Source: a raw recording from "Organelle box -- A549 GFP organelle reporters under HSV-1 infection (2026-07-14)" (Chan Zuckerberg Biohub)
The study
Live A549 human lung adenocarcinoma cells, each well carrying one GFP-tagged organelle marker, are left uninfected or given mCherry-tagged herpes simplex virus 1 (HSV-1) at MOI 3 and imaged on a spinning-disk confocal. For this marker there are 32 infected fields (wells C1, D1) and 16 uninfected fields (A1, B1).

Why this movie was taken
It is one field of a systematic collection, not chosen for what it shows, and may be uneventful. This field received virus. Four panels: top left, GFP-tagged NCLN (endoplasmic reticulum marker), maximum projection that may not span the cells' whole depth; top right, label-free phase, one plane; bottom left, the virus's mCherry, which reports infection by filling infected cells, one plane; bottom right, Hoechst (DNA), one plane. Seven frames, at 0, 3, 6, 9, 12, 15 and 18 h after virus addition; 0.351 µm per pixel. Cells can move, divide or detach unseen between frames. Fluorescence is shown at fixed contrast with gamma 0.7, and the brightest parts can saturate; bleaching, drift and focus are uncorrected. Fields of one well may overlap and are not independent replicates.

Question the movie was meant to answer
Do the ER marker, cell shape, viral mCherry signal and nuclear DNA stain change over 18 h after virus addition, and if so when and in which cells?

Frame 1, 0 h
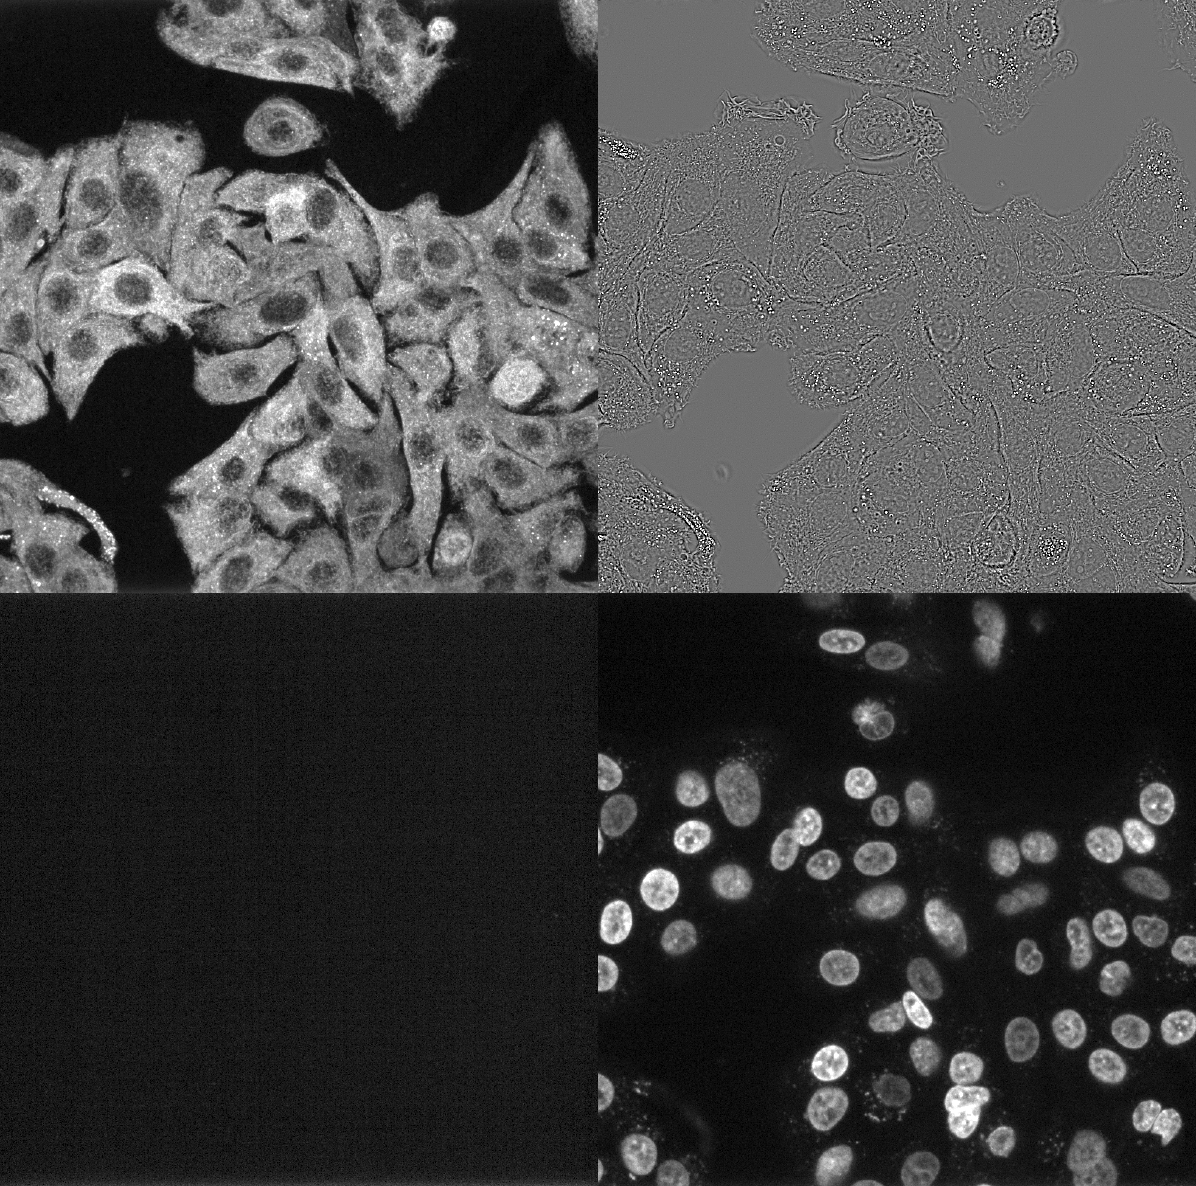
These A549 cells are lung epithelial cells growing as flat, touching islands, with an ER that runs through the cytoplasm and is continuous with the nuclear envelope. NCLN (nicalin) is an ER membrane protein that, in other work, belongs to a complex helping multi-spanning membrane proteins fold and insert. HSV-1 is known to deliver its genome through nuclear pores, express and copy it inside the nucleus, push host chromatin aside, and send new capsids out across the nuclear envelope. It also loads the ER with viral glycoproteins, so ER, nucleus and cell shape could each respond, and at different times.

At 0 h the cells show no sign of infection. No mCherry rises above background, as expected before viral genes have had time to be expressed; this cannot tell us which cells have taken up virus. NCLN fills the cytoplasm, fine-grained with scattered bright spots, and leaves the nuclei dark. Its level varies between neighbours, and a few compact cells look brightest, probably because their ER is stacked in a thicker body. Most nuclei are smooth ovals with textured chromatin. Some are lobed or overlapping, and a few cells are already rounded, so later rounding or odd nuclei will not by themselves prove infection.

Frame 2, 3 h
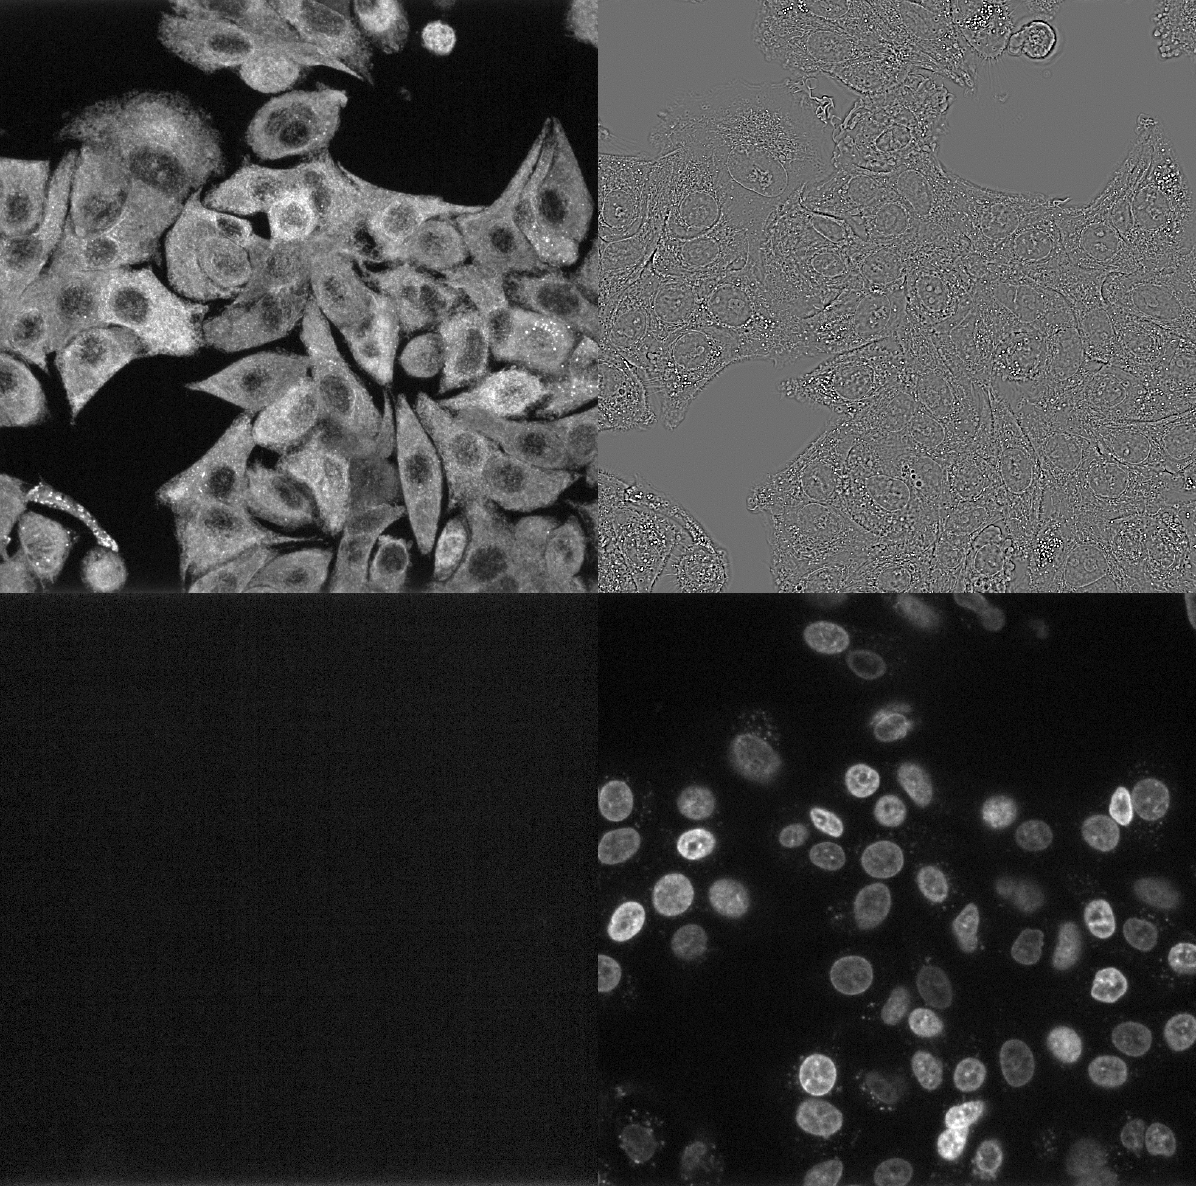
The cells are still behaving mainly as motile epithelial cells, but viral gene expression has just become detectable in one of them: a small rounded cell at the lower-left edge holds faint, even mCherry, while the other cells stay near background. In other work the onset of HSV-1 gene expression varies by more than 3 h between cells under common protocols (PMC5671993), so infection may already be under way in cells that look dark.

The island rearranges meanwhile. One large cell at its upper edge spreads a broad front into open space, its NCLN thinning toward the margin, probably as ER extends into a flattening lamella. The formerly isolated cell above now meets the island, while cells in the lower interior narrow into spindles and gaps open between them. A few small round cells appear too. Ordinary migration could explain this; early loosening by virus remains possible.

NCLN still fills the cytoplasm, with no consistent redistribution. Most nuclei remain textured ovals, but one dim nucleus in the upper group now has Hoechst drawn into a rim around a hollow interior, with no clear mCherry in its cell. This may be an early replication compartment pushing chromatin aside.

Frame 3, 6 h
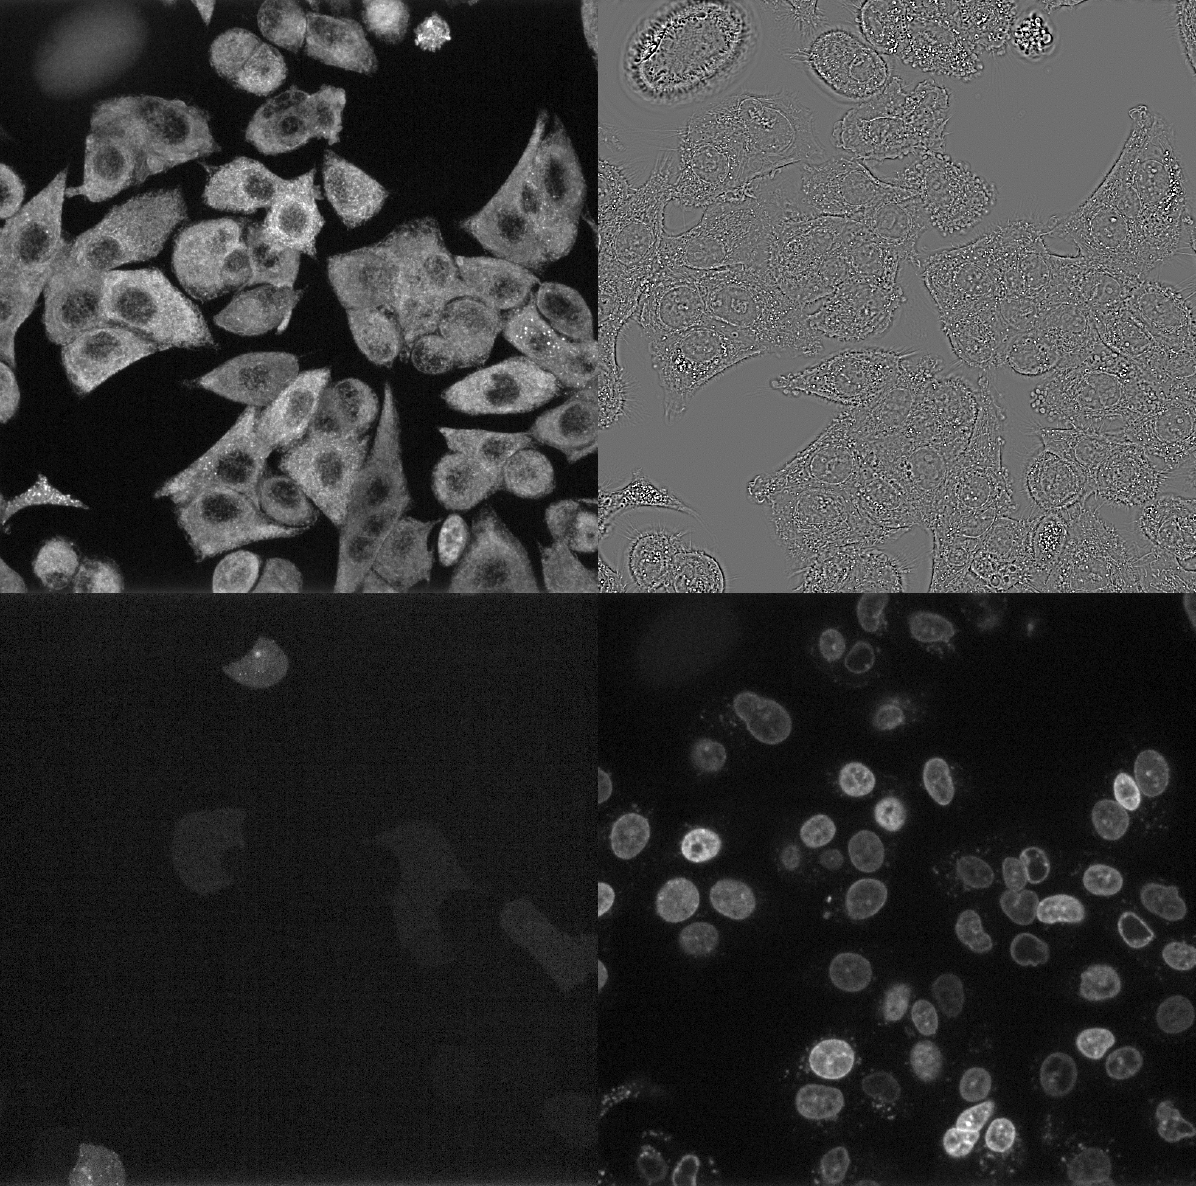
Viral gene expression now reaches a minority of cells: mCherry fills about ten, several of them barely above background, and most strongly a rounded cell at the top and another in the lower left corner. The spread probably reflects differences in viral dose and how quickly each genome became active; dark cells may still be infected.

Nuclei are changing in several of these cells. Hoechst fades centrally and remains as a thin rim, as expected when a growing viral replication compartment pushes host chromatin outward. The bright top cell is probably the one whose nucleus was already hollow at 3 h, which suggests that remodelling began before its reporter was detectable.

The island has broken into smaller groups, and cells cover about 58% of the field, down from 70% at 3 h. Many separating cells lack mCherry. Uninfected fields instead keep closing their gaps over these hours, so this contraction is probably a response to infection that precedes detectable reporter, not ordinary motility.

NCLN's dark nuclear shadow is weaker in mCherry-positive cells: the signal over the nucleus is about 0.9 of that beside it, against about 0.6 in negative cells. ER lying over the nucleus of a compacting cell could produce this in projection. One central group has blurred ER borders, but mCherry fills only part, favouring overlap over complete fusion.

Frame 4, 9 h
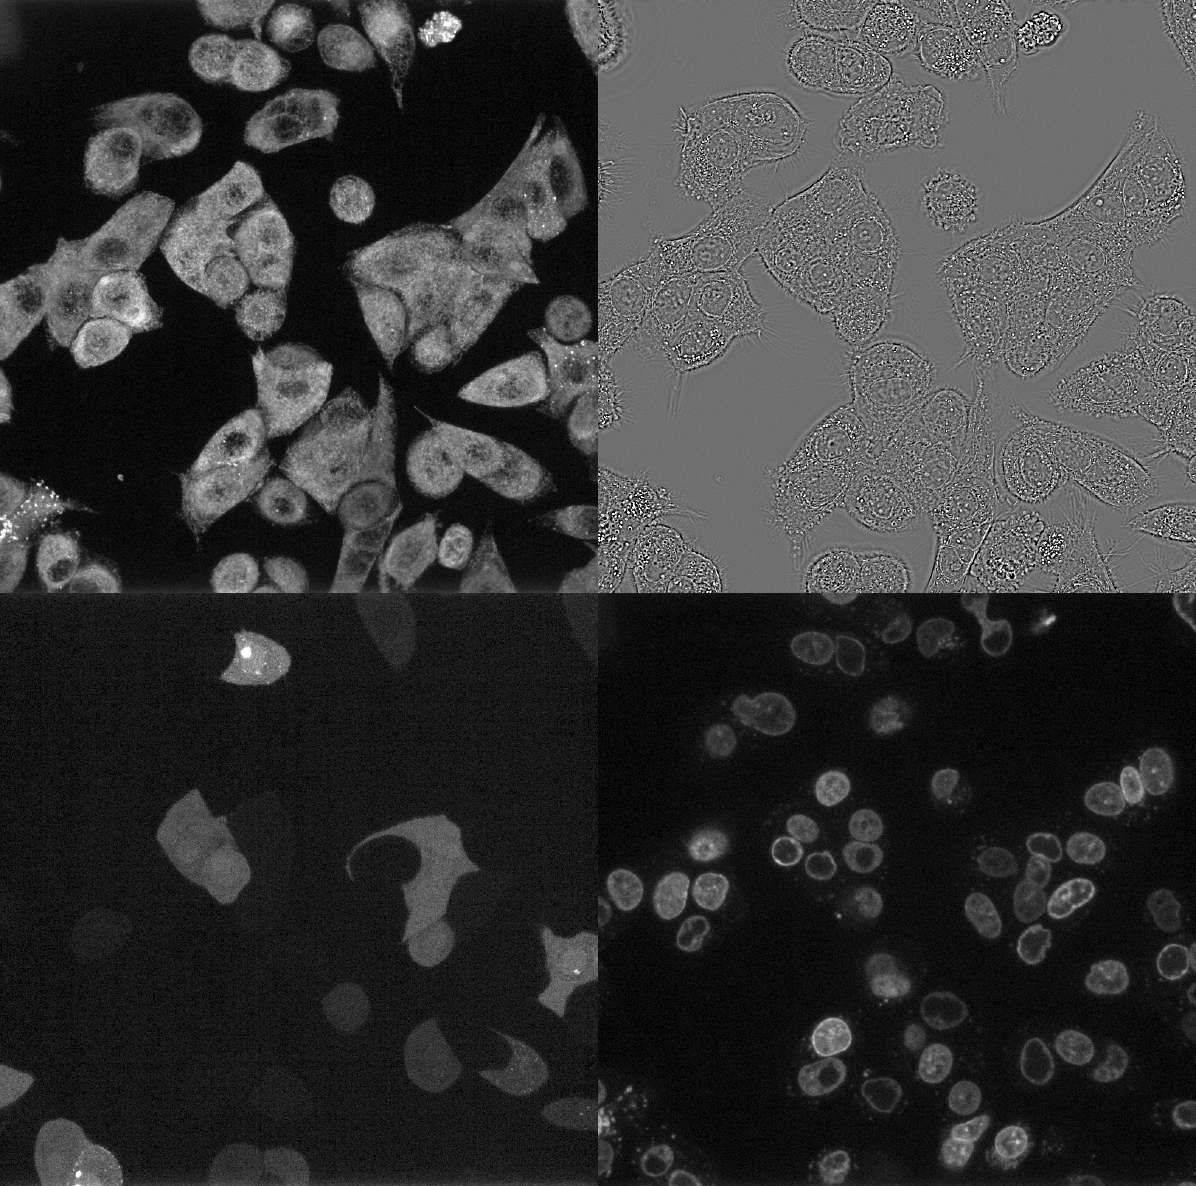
Infection is now advancing on two linked fronts, viral gene expression and nuclear remodelling. The cells positive at 6 h have brightened and about a dozen more now show mCherry, some barely above background, so the cells remain out of step.

The nuclear change increasingly follows mCherry. Hoechst is reduced to a rim in roughly 14 of 23 positive nuclei, while most dark neighbours keep textured nuclei. In the top doublet, the bright partner has a rimmed nucleus and the dark one does not. This fits growing replication compartments displacing host chromatin.

The ER's most consistent change is that NCLN's nuclear shadow fades: signal over the nucleus rises from about two-thirds to nine-tenths of that beside it, most completely in positive cells, while uninfected cells stay near half. Thicker ER above the nuclei of compacting cells probably explains it; true ER rearrangement cannot be excluded. One mCherry-negative cell has rounded up alone, so rounding does not track the reporter cell by cell.

Some groups touch again, but cell cover falls further, to about 47%, so the overall retreat continues. In the central-right group, mCherry curves sharply around a dark cell, supporting separate cytoplasms there, though several nuclei lie within the positive region and local fusion remains possible.

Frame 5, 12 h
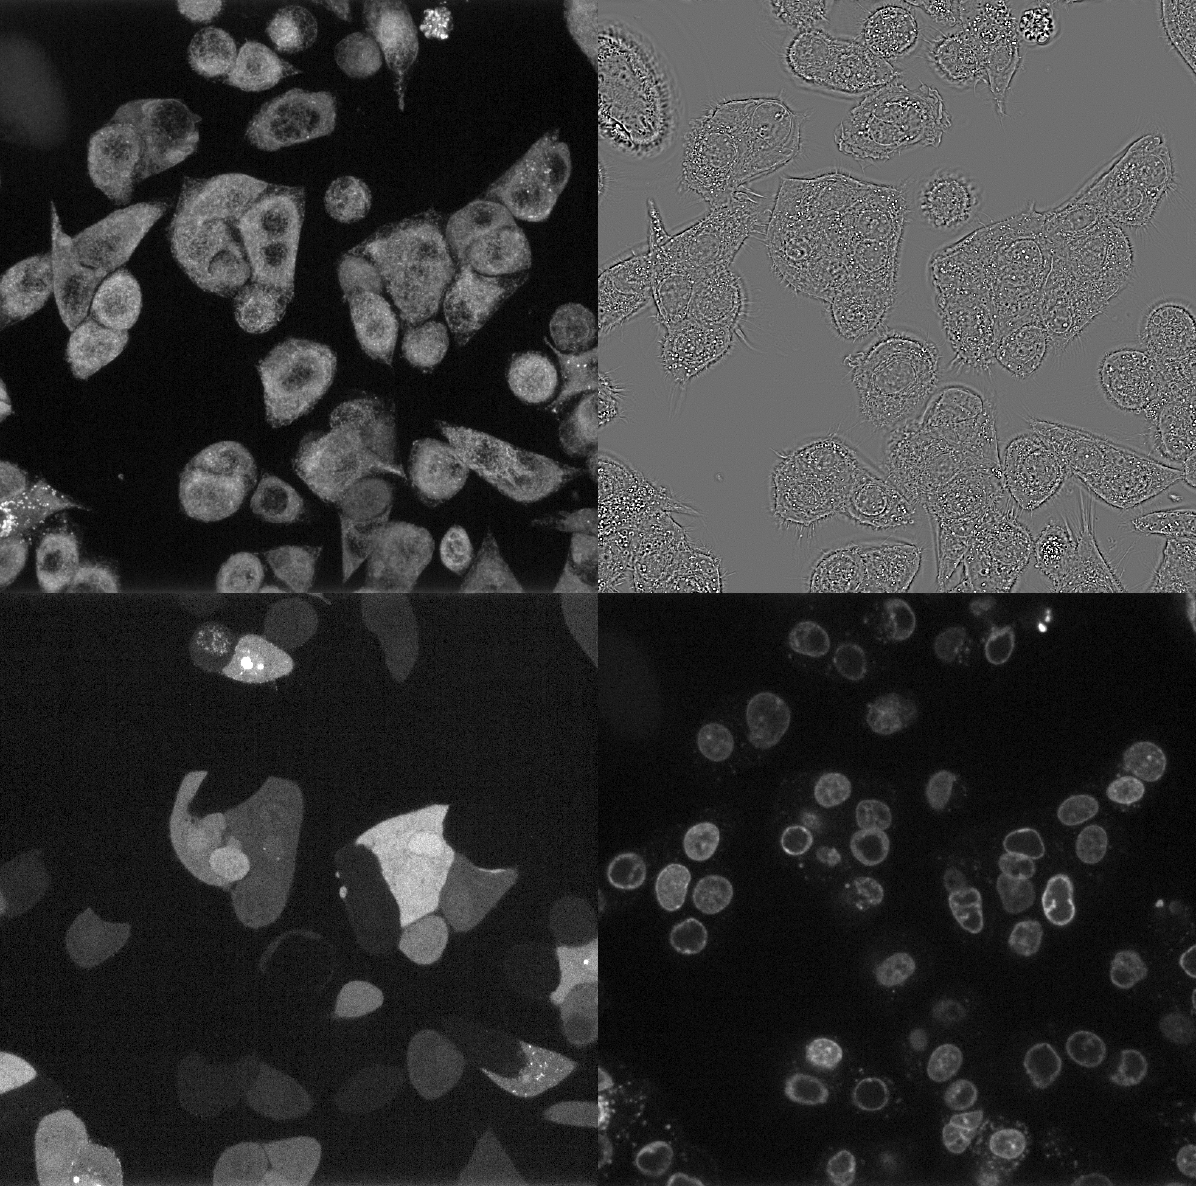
Infection is spreading to cells that lagged behind while early responders keep accumulating viral product. Roughly ten more cells now show mCherry; the brightest gain is in the central-right group. Late replication from the inoculum and spread from neighbours could both explain the newcomers. In the top doublet, the formerly dark partner now has dim, speckled mCherry and a more rimmed nucleus. A left-hand cell that was barely positive at 9 h has brightened, and its nucleus has gone from two dark cavities to a single hollow, strengthening the link to replication compartments, while the mCherry-negative upper-left pair keeps textured chromatin.

In one lower-right cell NCLN has changed from fine grain to coarse strands. This cell partly overlaps a brighter, speckled neighbour but is itself only just above background in mCherry and keeps a textured nucleus. The strands could be early ER reorganisation or flattening; most positive cells do not share them. The nuclear shadow of NCLN stays faint in most cells.

The central-right group's mCherry resolves into sharply bounded cells of different brightness, arguing against wholesale fusion. The brightest territory still spans several nuclei, so local fusion remains possible.

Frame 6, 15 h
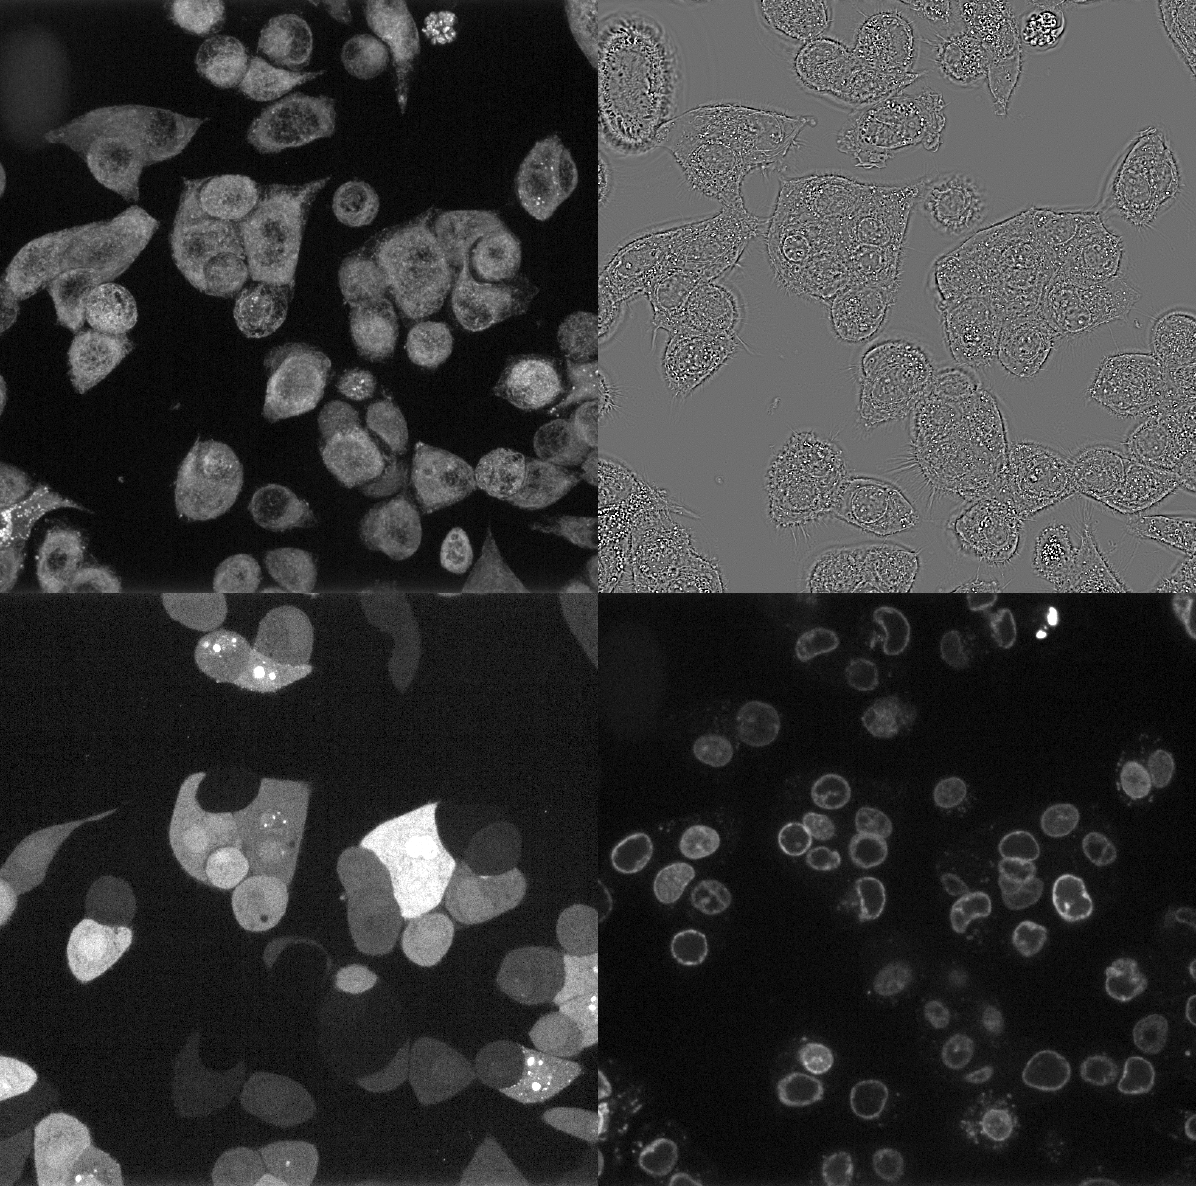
Infection is now deepening in established cells and taking hold in late responders. The hollow-nucleus left-hand cell has jumped from dim to bright mCherry, and its newly positive neighbour's nucleus has gone from textured to dark compartments, probably replication sites pushing chromatin aside. The compact cell notched into the central cluster, textured and dark at 12 h, now has a rimmed nucleus and mCherry just above background, so marked remodelling can accompany very little reporter. The upper-left pair, still mCherry-negative with textured nuclei, spreads out again.

In the top doublet, the lagging partner's many fine mCherry specks have given way to fewer, larger foci, perhaps by merging or aggregation. In the central cluster, the lower round cell now outshines the cell above, showing two cytoplasms where one territory seemed continuous.

The lower-right cell with strand-like NCLN at 12 h has rounded up and become clearly mCherry-positive, its ER now patchy instead of stranded, so the coarse pattern changed with cell shape without returning to fine grain. Several other compact positive cells also have patchy NCLN, but an mCherry-negative round cell does too, so rounding could explain it.

